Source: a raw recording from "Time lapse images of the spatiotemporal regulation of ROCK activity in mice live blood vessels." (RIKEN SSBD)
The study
Subcutaneous arterioles of living mice were imaged by two-photon microscopy before and after focal laser ablation. Mice carried FRET biosensors for ROCK, ERK or PKA, or a calcium sensor in smooth muscle; some received fasudil, hexamethonium, atropine or PBS.

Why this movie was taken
It is one of several ROCK-sensor recordings in mice given fasudil, a ROCK inhibitor (presumably before recording; dose unknown); the collection includes PBS controls. One optical plane, 145 x 36 um, 0.284 um/pixel. Top: total sensor fluorescence (structure, not activity). Bottom: FRET/CFP ratio relative to its baseline median, blue 0.8, green 1.05, red 1.3 (higher = more ROCK activity), dimmed where signal is weak, grey where a detector saturated. 39 frames, 5.01 s apart, 0 to 190 s. Frames 1-10 are baseline; 11-14 are black, without images. Ablation is inferred to fall in this pause; imaging resumes at frame 15 (69 s). The saved target, presumably the ablation site, is 66% across and 84% down the field. Channel identities are inferred. The sensor is not specific to smooth muscle; ratios are uncalibrated, can shift with focus or drift, and are unreliable in burned tissue and flowing blood. No motion or focus correction.

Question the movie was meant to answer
With fasudil given, do vessel shape and the ROCK sensor ratio differ before and after laser ablation, and if so where and when?

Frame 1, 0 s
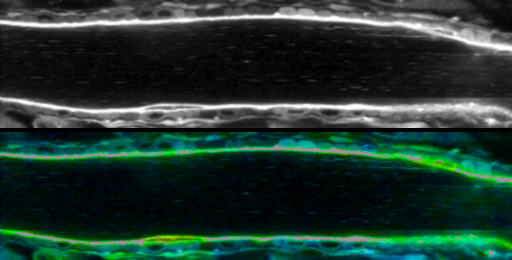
This is a living arteriole cut lengthwise. A thin, very bright lining, probably endothelium with the adjacent elastic layer, borders the lumen. Outside it, smooth muscle cells wrap around the vessel, so the plane cuts them crosswise as a row of rounded profiles; several have dark centres, probably nuclei lacking sensor. Looser, fainter connective tissue lies beyond.

Smooth muscle sets the diameter. Calcium activates myosin light-chain kinase, while RhoA-ROCK inhibits myosin phosphatase, so myosin stays phosphorylated and force persists. Fasudil blocks ROCK's ATP site and should weaken that second arm, leaving calcium-driven contraction possible. The coming laser injury, aimed at the lower wall, asks whether an arteriole can still constrict and raise its ROCK signal under the drug.

At baseline the vessel is open, about 22 µm across over most of its length, with smooth walls and no focal constriction. The taper at one end may be real narrowing or the vessel leaving the plane. Short streaks in the lumen are probably blood-borne particles carried by flow. The muscle layer reads below the lining, but part of the lining is saturated, and different cell types need not share a baseline. One uncalibrated frame cannot show how completely fasudil has suppressed ROCK.

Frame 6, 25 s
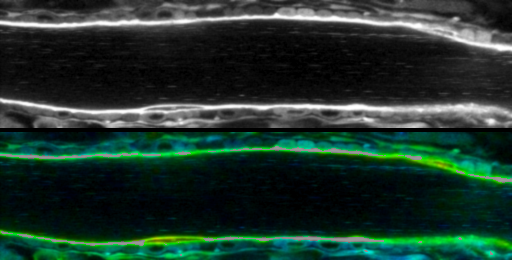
The arteriole is holding a steady diameter, so its smooth muscle is neither visibly tightening nor relaxing before the injury. Both walls keep their course, the muscle cells keep their rounded outlines, and no spontaneous vasomotion appears over 25 s. That fits muscle at low, constant tone under fasudil, but an undrugged arteriole can also sit still this long. Fresh streaks in the lumen in each frame indicate that blood keeps flowing.

The ROCK sensor ratio shows no sustained rise or fall in the muscle; its slight shifts are within frame-to-frame variation. Two spindle-shaped swellings of the lining, one on each wall, stay at a higher ratio. They are probably endothelial cell bodies bulging around their nuclei, though saturation hides much of the neighbouring lining from comparison.

At the tapering end, the lining briefly sharpens or doubles, then reverts. Pulse or breathing probably moves this oblique stretch through the focal plane, so small later changes there will need caution.

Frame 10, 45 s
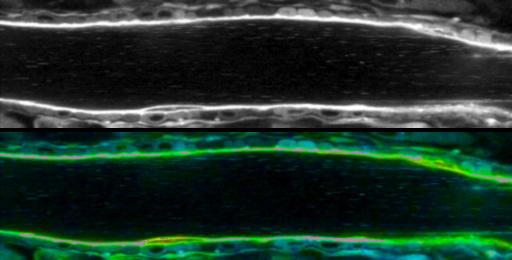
The arteriole ends its baseline much as it began, with its smooth muscle at steady tone: both walls keep their course, the muscle profiles neither shorten nor thicken, and blood keeps streaking through the lumen. The open part stays about 21 to 24 µm across, widest mid-vessel, and no point along it changes by more than about half a micrometre in 45 s.

The ROCK sensor ratio is nearly flat. Muscle and surrounding tissue creep up together by only 1-2% over the whole baseline, which could be unequal bleaching of the two fluorophores as easily as biology. The endothelial swelling on the lower wall stays high and the muscle stays lower. A steady ratio shows stable signalling, not how far fasudil has lowered it.

At the tapering end, faint extra lines lie just inside both walls at 45 s. Similar lines were there at 0 s and come and go, so this is probably the oblique stretch moving slightly through the plane; the main linings do not move inward.

Around the planned target, the lining is continuous and the muscle cells beneath it are intact, so a lasting break or inward bend there after the pause would stand out against this baseline.

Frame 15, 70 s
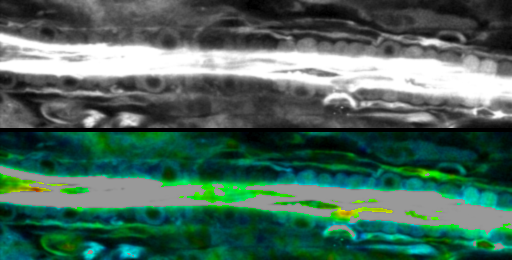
The arteriole has constricted hard during the unseen pause. Both walls have moved inward along the whole field, and the roughly 23 µm lumen has given way to a saturated band about 7 to 12 µm wide. This band is probably folded, compressed lining, with a few dark slits of residual lumen. The muscle cells are plumper and tightly packed, as expected when a ring shortens. Some focal shift is likely too, but rounded profiles on both sides argue against a simple grazing cut.

A bright crescent with specks at the planned target is probably burned tissue; the muscle row is interrupted there. Constriction extends far beyond it, so a signal has probably spread, perhaps through electrical coupling or nerves.

The muscle's ROCK ratio remains low, without a clear rise. Fasudil therefore did not prevent contraction, which calcium could drive through myosin light-chain kinase. Saturation hides most of the lining, and the warm patch near the burn is unreliable. Flow streaks are gone, suggesting severely reduced flow.

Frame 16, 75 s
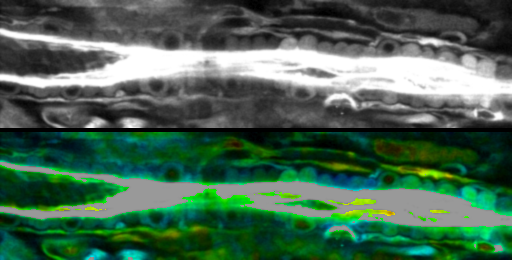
The arteriole is starting to reopen, but only in the stretch farthest from the burn. There the walls have separated over about 35 µm, leaving a dark lumen roughly 10 µm wide that ends in a frayed point where the folded lining still meets. The lower muscle cells flatten and the tissue outside shifts outward, while the burn crescent stays put, so this is probably true widening and not just a focus change.

Blood pressure is probably prying the lining apart as the muscle here loses force. Blocking ROCK would let myosin phosphatase end contraction sooner; in isolated inner-ear arteries, fasudil relaxed a constriction without lowering calcium [PMC1315339]. A fading calcium signal could do the same here. The middle and the segment beside the burn stay closed, perhaps because the stimulus is stronger or lasts longer there.

A ROCK response may be beginning near the injury. The plump muscle cells flanking the burn step up to about 5% above their baseline while still contracted, and connective-tissue strands outside also rise. Muscle in the reopening segment has not changed, and cells directly opposite the burn read about 5% below baseline. One step this small could still include movement.

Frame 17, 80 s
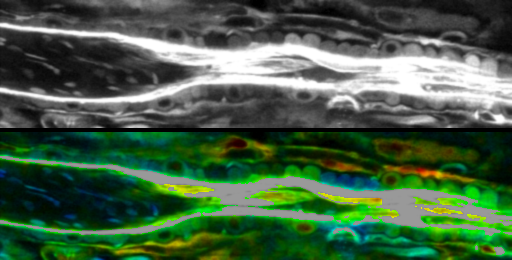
The arteriole's reopening is travelling toward the burn. The lumen in the far segment has widened from about 10 to 16-17 µm, and its tip has advanced roughly 20-25 µm in 5 s. Muscle cells on the lower wall there flatten as their rings lengthen, and the folded lining stretches into a thin, smooth sheet, supporting real dilation. Pressurised blood is probably inflating the vessel as muscle force falls, unzipping the lining from the open end.

Blood particles have returned there, now as compact, variously tilted shapes, so flow is probably slow against the remaining constriction. Dark slits are opening mid-vessel, but the muscle opposite the burn stays plump and the lumen there is barely open. Contraction is therefore longest-lived near the injury.

Muscle ROCK signal is now clearly rising on both sides of the injury: the plump flanking cells reach about 12% above baseline and the upper-wall cells beyond the burn are close behind, while the already relaxing far muscle is up only about 3%. Connective-tissue strands rise too. Cells opposite the burn have instead dropped about 6% below their own baseline. Because these cells and the burn crescent do not rise, a detector drift across the whole field is unlikely.

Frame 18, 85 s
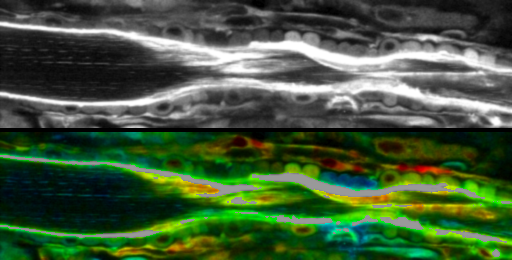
The arteriole is now reopening on both sides of the burn, so relaxation is not simply a wave from one end. Beyond the injury, the packed lining has separated within 5 s into dark lumen roughly 10 µm across, still crossed by a thin strand that is probably an unflattened fold. The wall beside the burn remains pinched, as expected if the contractile stimulus is strongest or lasts longest there. In the far segment, tilted particles have given way to long, fine streaks, so blood is moving fast again, probably because a continuous path has reopened.

The ROCK ratio is climbing through most of the muscle, in graded fashion. The plump cells flanking the pinch are nearly 20% above baseline, mid-vessel muscle about 10%, and the far segment about 5%. Cells opposite the burn sit about 6% below their baseline, perhaps from laser effects on the sensor or on the cells. A rise that grows as the vessel widens does not match ROCK driving the initial contraction; it fits a delayed signal spreading from the injury. Connective-tissue strands rise as well, so the response is not confined to contractile cells. High values in newly unsaturated folds lack a matched baseline.

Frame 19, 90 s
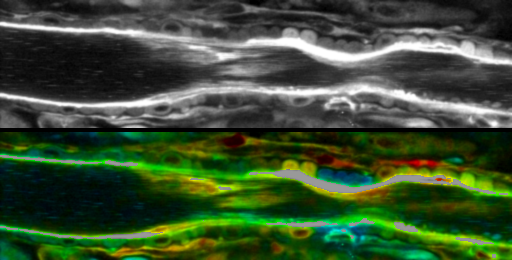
The arteriole beyond the burn has now opened into one clear lumen, about 12-13 µm across. The strand that divided it has gone, which supports an unflattened fold being pulled out as muscle rings lengthened. Fine streaks now run through this segment too, so blood is probably passing the remaining pinch. Mid-vessel folds are fainter and more spread out, though some may have left the plane.

The segment beside the burn is still the narrowest, at roughly 5-6 µm, with the opposite wall bowed inward, so constriction is becoming local. Beyond the burn, small rounded bodies, about 2-3 µm, lie along the lower lining, whose edge is jagged. They could be platelets sticking to injured endothelium, or residual folds; persistence would help decide.

Muscle ROCK ratio is still climbing, but more slowly: the plump cells flanking the pinch are about 23% above baseline, mid-vessel muscle about 14%, and the far segment about 6%. Cells opposite the burn stay about 5% below their own baseline. The rise still accompanies widening, so it does not look like the driver of contraction. Calcium loss or myosin phosphatase could be releasing force despite a stronger ROCK signal, especially with fasudil present.

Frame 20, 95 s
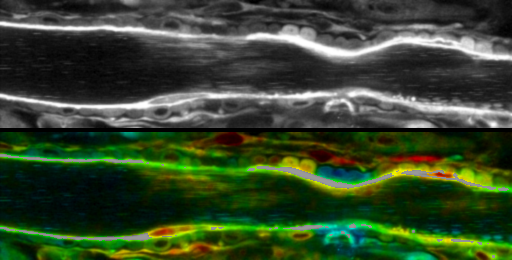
The arteriole is widening along its whole length, and even the pinch is now yielding. The far segment is about 20 µm across, still short of its 23 µm baseline; mid-vessel reaches about 13-16 µm, and the pinch widens from roughly 5-6 to 8 µm. Mid-vessel folds have largely given way to faint streaks, and the lining has thinned, so pressure is probably stretching it flat as muscle force fades. Opposite the burn, the wall still bows inward, keeping residual contraction local.

Spindle-shaped swellings on each wall stand out again with high ROCK ratios. They resemble the baseline endothelial bodies, but now read about 6% and 11% above their own earlier levels, so re-exposure alone does not explain them; endothelium may be responding too, although saturation still hides part of the lining. The plump muscle cells flanking the pinch are about 24% above baseline and levelling off, while mid-vessel muscle reaches about 15%. Cells opposite the burn remain slightly below their own baseline.

The small bodies beyond the burn persist as the lining smooths, favouring adherent platelets over folds, though without a platelet marker this remains a guess.

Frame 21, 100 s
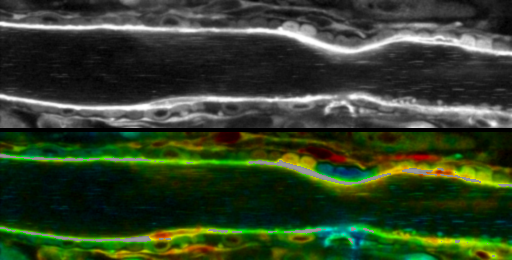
The arteriole's muscle has now let go substantially everywhere except around the injury. Mid-vessel, the lumen widens from about 13-14 to 17-18 µm in 5 s, and the last hazy folds there give way to a smooth lining and fine flow streaks. The far segment changes little at about 21 µm, some 2 µm under baseline, so a little tone probably remains. The pinch opens from about 8 to 10-11 µm, but the wall opposite the burn still bows inward. Relaxation therefore ends latest where the injury stimulus was presumably strongest.

Muscle ROCK ratio is high well beyond the pinch. The plump flanking cells are at about 25% above baseline and barely changing, mid-vessel muscle is about 16% up, and the far segment about 7% up and still rising. This gradient suggests a signal strongest near the injury and later with distance, one that fasudil has not fully suppressed. Cells opposite the burn remain about 5% below their baseline.

The small bodies beyond the burn persist on the lining despite restored flow, which again favours adhesion.

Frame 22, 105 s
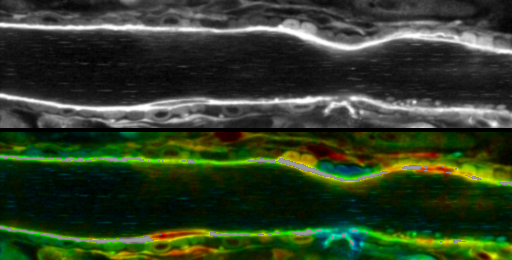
The arteriole's relaxation is slowing: the far segment is at about 21 µm and mid-vessel gains about 1 µm to 18-19 µm, while the pinch gains nearly 2 µm, to roughly 12 µm. The wall opposite the burn still bows inward, so any remaining muscle shortening is mostly local, although injured, stiffened wall could also hold it in. Blood keeps streaming past.

Beyond the burn, the small bodies now stand out individually on the luminal side of the lining, one brighter than the rest. Their persistence in flow further favours adherent platelets or other blood cells, and their changing arrangement suggests some are loosely held. Above the burn, the lining dims over 3-4 µm, consistent with endothelial damage or lost sensor, but no blood visibly escapes.

Muscle flanking the pinch has reached its highest ROCK ratio, about 26% above baseline, and is now flat, while the far segment is still edging up. Cells opposite the burn stay slightly below baseline. The endothelial bodies on both walls read about 10-14% above their own baseline. As some lining was saturated earlier, their time course is incomplete, but the level itself is raised.

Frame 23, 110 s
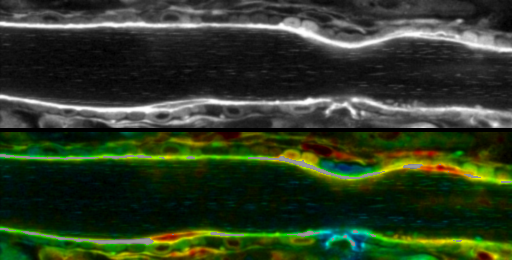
The arteriole is still relaxing slowly along its whole length, most visibly between the mid-vessel and the injury. Just before the pinch, the lumen widens by about 1.5 µm to 19-20 µm as the upper wall straightens, and the pinch itself gains about 1 µm, to roughly 13 µm. The opposing walls shift slightly outward in opposite directions, which favours real dilation over tissue drift. The far segment also gains about 1 µm, to 22 µm, so its muscle is still giving up a last little tone, while the inward bow opposite the burn keeps shrinking. That slow yielding suggests residual contraction is fading, and argues against a wholly fixed, stiffened wall.

The small bodies beyond the burn are fewer, and the brighter one no longer stands out. Those farthest along have gone from the plane, perhaps detached, while a cluster nearer the burn keeps its place.

The two plump muscle cells flanking the pinch hold at about 25% above their ROCK baseline, and the far segment creeps up to about 9%. Cells opposite the burn stay below their baseline, so widening continues without any matching fall in the measured ROCK signal.

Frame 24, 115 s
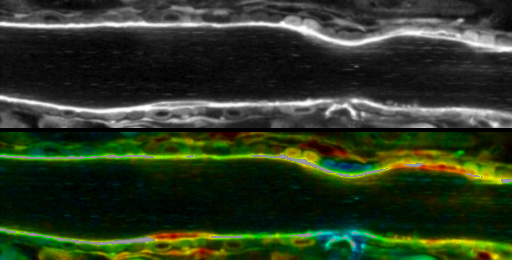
The arteriole is still yielding slowly at the injury, where muscle force is probably fading last. The pinch gains slightly under 1 µm, to about 14 µm, mainly because the wall opposite the burn bows in less. In the neighbouring mid-vessel stretch, the lumen also gains about 1 µm and looks straighter, while the far segment gains less than half a micrometre. Opposing walls moving apart again fits dilation, though each step is now close to the size of tissue movement. Blood still streaks through the lumen.

The two plump muscle cells flanking the pinch stay at about 25% above their ROCK baseline, unchanged within flicker. Their signal has therefore been flat for about 15 s while the vessel kept widening, so it does not track muscle force here. Cells opposite the burn stay slightly below baseline.

The small bodies nearest the burn remain on the lining at the same places, so these at least are attached, while the ones farther along are no longer seen.

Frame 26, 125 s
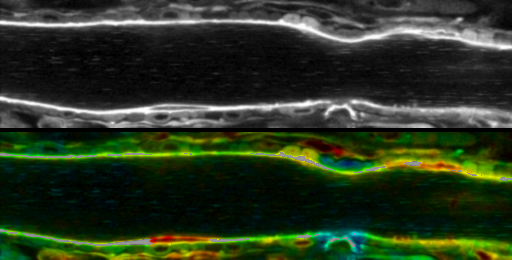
The arteriole is completing its relaxation, with expansion shared along its length. Mid-vessel gains about 2 µm over 10 s and the far segment just under 1 µm, putting both near 23 µm, their baseline diameter. The pinch reaches about 15 µm. The two walls shift outward in opposite directions, so this is probably dilation more than drift. The wall opposite the burn still bows inward, from residual contraction or local damage.

The lower-wall endothelial body flattens against the muscle and its dark core sharpens, probably the nucleus. Its ROCK ratio holds about 10% above baseline, and the body on the upper wall beyond the burn is raised by a similar or slightly larger amount. Stretch or returning flow could activate ROCK in both, but focus and cleared saturation remain alternatives.

The plump muscle cells flanking the pinch have begun a slow decline, from about 25% to 23% above baseline, just as the far segment reaches its own peak of about 10%. The signal therefore seems to rise and fall later with distance. Cells opposite the burn have come back close to their baseline.

Small bodies persist on the lining beyond the burn, favouring attachment.

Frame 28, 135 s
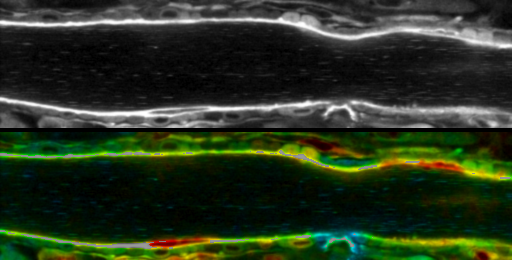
The arteriole is making its last slow adjustment at the injury. The pinch gains about 1 µm, to 16-17 µm, mostly because the wall opposite the burn bows in less, while the burn crescent stays put. The far and mid-vessel segments gain only about 0.5 µm. Continued yielding again favours fading contraction over fixed, stiffened wall, although a shallow bow remains.

As that wall moves outward, the muscle layer opposite the burn thins and its ROCK ratio rises from near baseline to about 5% above it over two steps. This could be sensor recovery or a small true rise, but a thinner layer also picks up more light from the neighbouring lining. The plump cells flanking the pinch keep declining slowly, from about 23% to 21% above baseline.

The endothelial bodies on both walls stay raised, each more than 10% above baseline, without a clear new step. Stretch, restored flow or a focus shift could explain both. The small bodies stay on the lining in flowing blood, supporting attachment.

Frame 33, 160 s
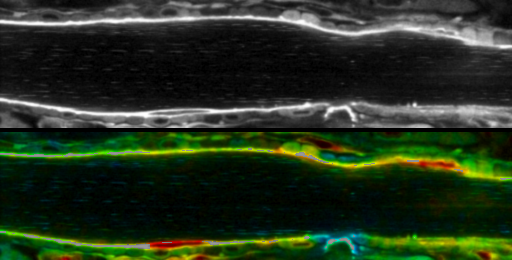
The arteriole's relaxation is nearly over, with the last slow yielding at the injury. The pinch gains about 1-1.5 µm over 25 s, to about 18 µm, mainly because the wall opposite the burn bows in less. The far and mid-vessel segments settle near 24 µm, up to about 1 µm wider than at baseline. Fading contraction still explains the pinch, with a shallow bow remaining.

The two plump muscle cells flanking the pinch continue to decline in ROCK ratio, from about 21% to 18-19% above baseline. ROCK signal that peaks after the strongest constriction and subsides slowly looks more like a delayed response than its trigger, though flattening or focus could contribute. Cells opposite the burn now read slightly above their own baseline, but far below their neighbours.

At 140 s a hazy body and a bright speck appeared in the lumen just beyond the burn, mostly gone by 145 s. Their unstreaked shapes suggest slow or briefly tethered material, perhaps a platelet clump or burn debris. From 145 s a bright body stands on the lining farther along, at the site where one already stood out around 95-105 s, and it keeps its place through 160 s, suggesting attachment without a growing thrombus.

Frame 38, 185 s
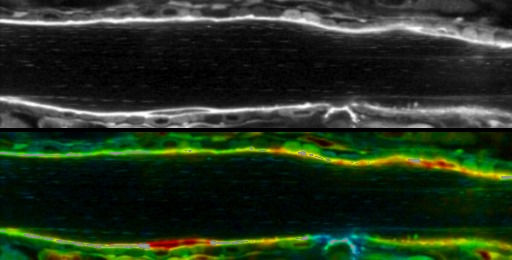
The arteriole has essentially finished relaxing. Its far segment holds near 24 µm, about 1 µm wider than before the injury, and the pinch gains at most about 1 µm, again because the wall opposite the burn flattens slightly. A small dilation past baseline could reflect lost tone or restored flow, but is close to what a focus change could produce. The shallow bow that remains could be a trace of contraction or local damage. At 170-175 s the lining beyond the burn doubles and blurs, then reverts by 180 s. As in baseline, this is probably tissue moving through the plane, not renewed contraction.

The two plump muscle cells flanking the pinch fall further in ROCK ratio, to about 14% above baseline and close to their mid-vessel neighbours. With the vessel now almost still, flattening explains this less well, so a fading local signal becomes more plausible. The lining opposite the burn flickers a few percent around a level already reached by 150-170 s, so nothing new is established there. Muscle there stays near its own baseline, well below its neighbours.

Three small bodies keep their places on the lining beyond the burn while blood streaks past. They are probably attached platelets or debris, with no growing thrombus; the brightest dims as the plane shifts.

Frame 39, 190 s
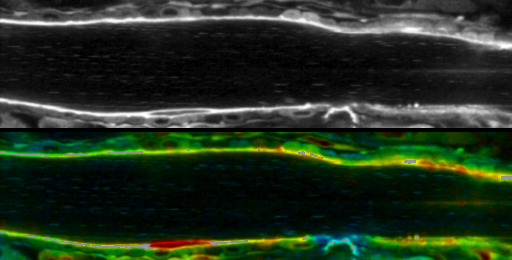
The arteriole ends the recording reopened and with flow restored: the far and mid-vessel segments hold about 1 µm above baseline diameter, and the pinch ends near 19 µm against a baseline of 22. Just beyond the bow, the upper lining sits up to about 1 µm farther inward and the muscle outside looks thicker. One frame cannot separate slight re-tightening from tissue moving through the plane, which I favour because the same stretch shifted and reverted earlier.

The plump muscle cells flanking the pinch stay near their neighbours' ROCK level, but mid-vessel and flanking muscle both remain about 13% above baseline and the far segment about 5%. The ratio in the lining opposite the burn slips a few percent, within its recent flicker. The brightest attached body sharpens again in place, so its dimming was focus, without thrombus growth.

Under fasudil, this vessel still constricted strongly, then relaxed over about two minutes, last at the injury. Muscle ROCK signal rose broadly after relaxation had begun in the far segment, most steeply beside the burn, and only partly subsided. It therefore outlasted the constriction. Whether fasudil shortened the constriction or blunted the rise depends on comparison with PBS.

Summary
Arteriolar smooth muscle sets diameter through two arms: calcium drives myosin phosphorylation, and ROCK prolongs it by inhibiting myosin phosphatase [PMC4033950]. Fasudil should weaken the second. From 0 to 45 s the vessel held steady at about 21-24 µm, with flowing blood and a nearly flat ROCK ratio.

When imaging resumed near 70 s, the whole visible vessel had constricted. Its muscle cells were plump, its lumen was filled with folded, saturated lining, and a probable burn marked the lower wall. The segment farthest from the burn reopened from 75 s. Flow streaks returned there by 85 s, and the vessel beyond the burn had also begun to open. By 100 s the main narrowing was a local pinch, about 10-11 µm wide. It widened to about 15 µm by 125 s and 19 µm by 190 s, with a shallow bow left opposite the burn; the rest ended about 1 µm wider than baseline.

Muscle ROCK ratio was at or just below baseline at 70 s, then rose as the vessel relaxed. Cells flanking the pinch reached about 25% above baseline by 100 s, held to about 115 s, then declined to about 14% by 190 s. Mid-vessel muscle rose about 17%, and the far segment about 10%, peaking near 125 s. Cells opposite the burn fell about 6%, returning to baseline by about 125-130 s.

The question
Yes for shape: the vessel is open at 0 s, constricted throughout at 70 s, narrowest at the injury at 100-125 s, and close to baseline but slightly bowed at 190 s.

Yes for the ROCK ratio, less securely. It rises from 75-80 s in muscle, connective tissue and endothelial bodies, most near the burn, but not in the burn or the muscle opposite it, which argues against a field-wide detector drift. It follows the strongest constriction, so it does not look like its trigger. Focus, movement, saturation and unequal bleaching could contribute, and contraction onset is unseen.

Fasudil did not abolish constriction. In two PBS recordings of this collection, the vessel was still largely shut 30-50 s after imaging resumed, whereas here reopening began within 5 s and away from the pinch was nearly complete at 30 s. Two other fasudil vessels also began reopening within about 5-20 s, though in one the burn site stayed narrow. This fits a shorter constriction under fasudil, as does work in isolated arteries, where fasudil reversed a sustained constriction without lowering calcium [PMC1315339]. With so few vessels, unknown ablation times and different burns, it is only suggestive. A blunted ROCK response is not evident: the tissue-wide ratio rose about 3-4% in the PBS recordings, and about 15%, 9% and 2% in the three fasudil ones.

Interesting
1. Constriction spans tens of micrometres from the burn, yet ends last beside it. A spreading electrical or nerve signal plus a longer-lasting local stimulus could explain this. The pattern is clear; the mechanism is a guess. Calcium imaging through ablation, with gap-junction or nerve blockade, would test it.

2. ROCK signal grows while muscle force falls, and is smaller and later with distance. A diffusing injury mediator could activate Rho in many cell types, with fasudil or falling calcium uncoupling it from contraction. The timing is clear; the cause is a guess, and the endothelial part could also reflect stretch or returning flow. A non-responsive sensor, z-stacks and receptor blockers would help.

3. Muscle opposite the burn reads low while adjacent cells rise. This sharp boundary is clear, but could mark sensor damage or truly reduced ROCK activity in cells along the laser's effect. A dead-sensor control, a viability dye and staining for phosphorylated ROCK targets would separate these.

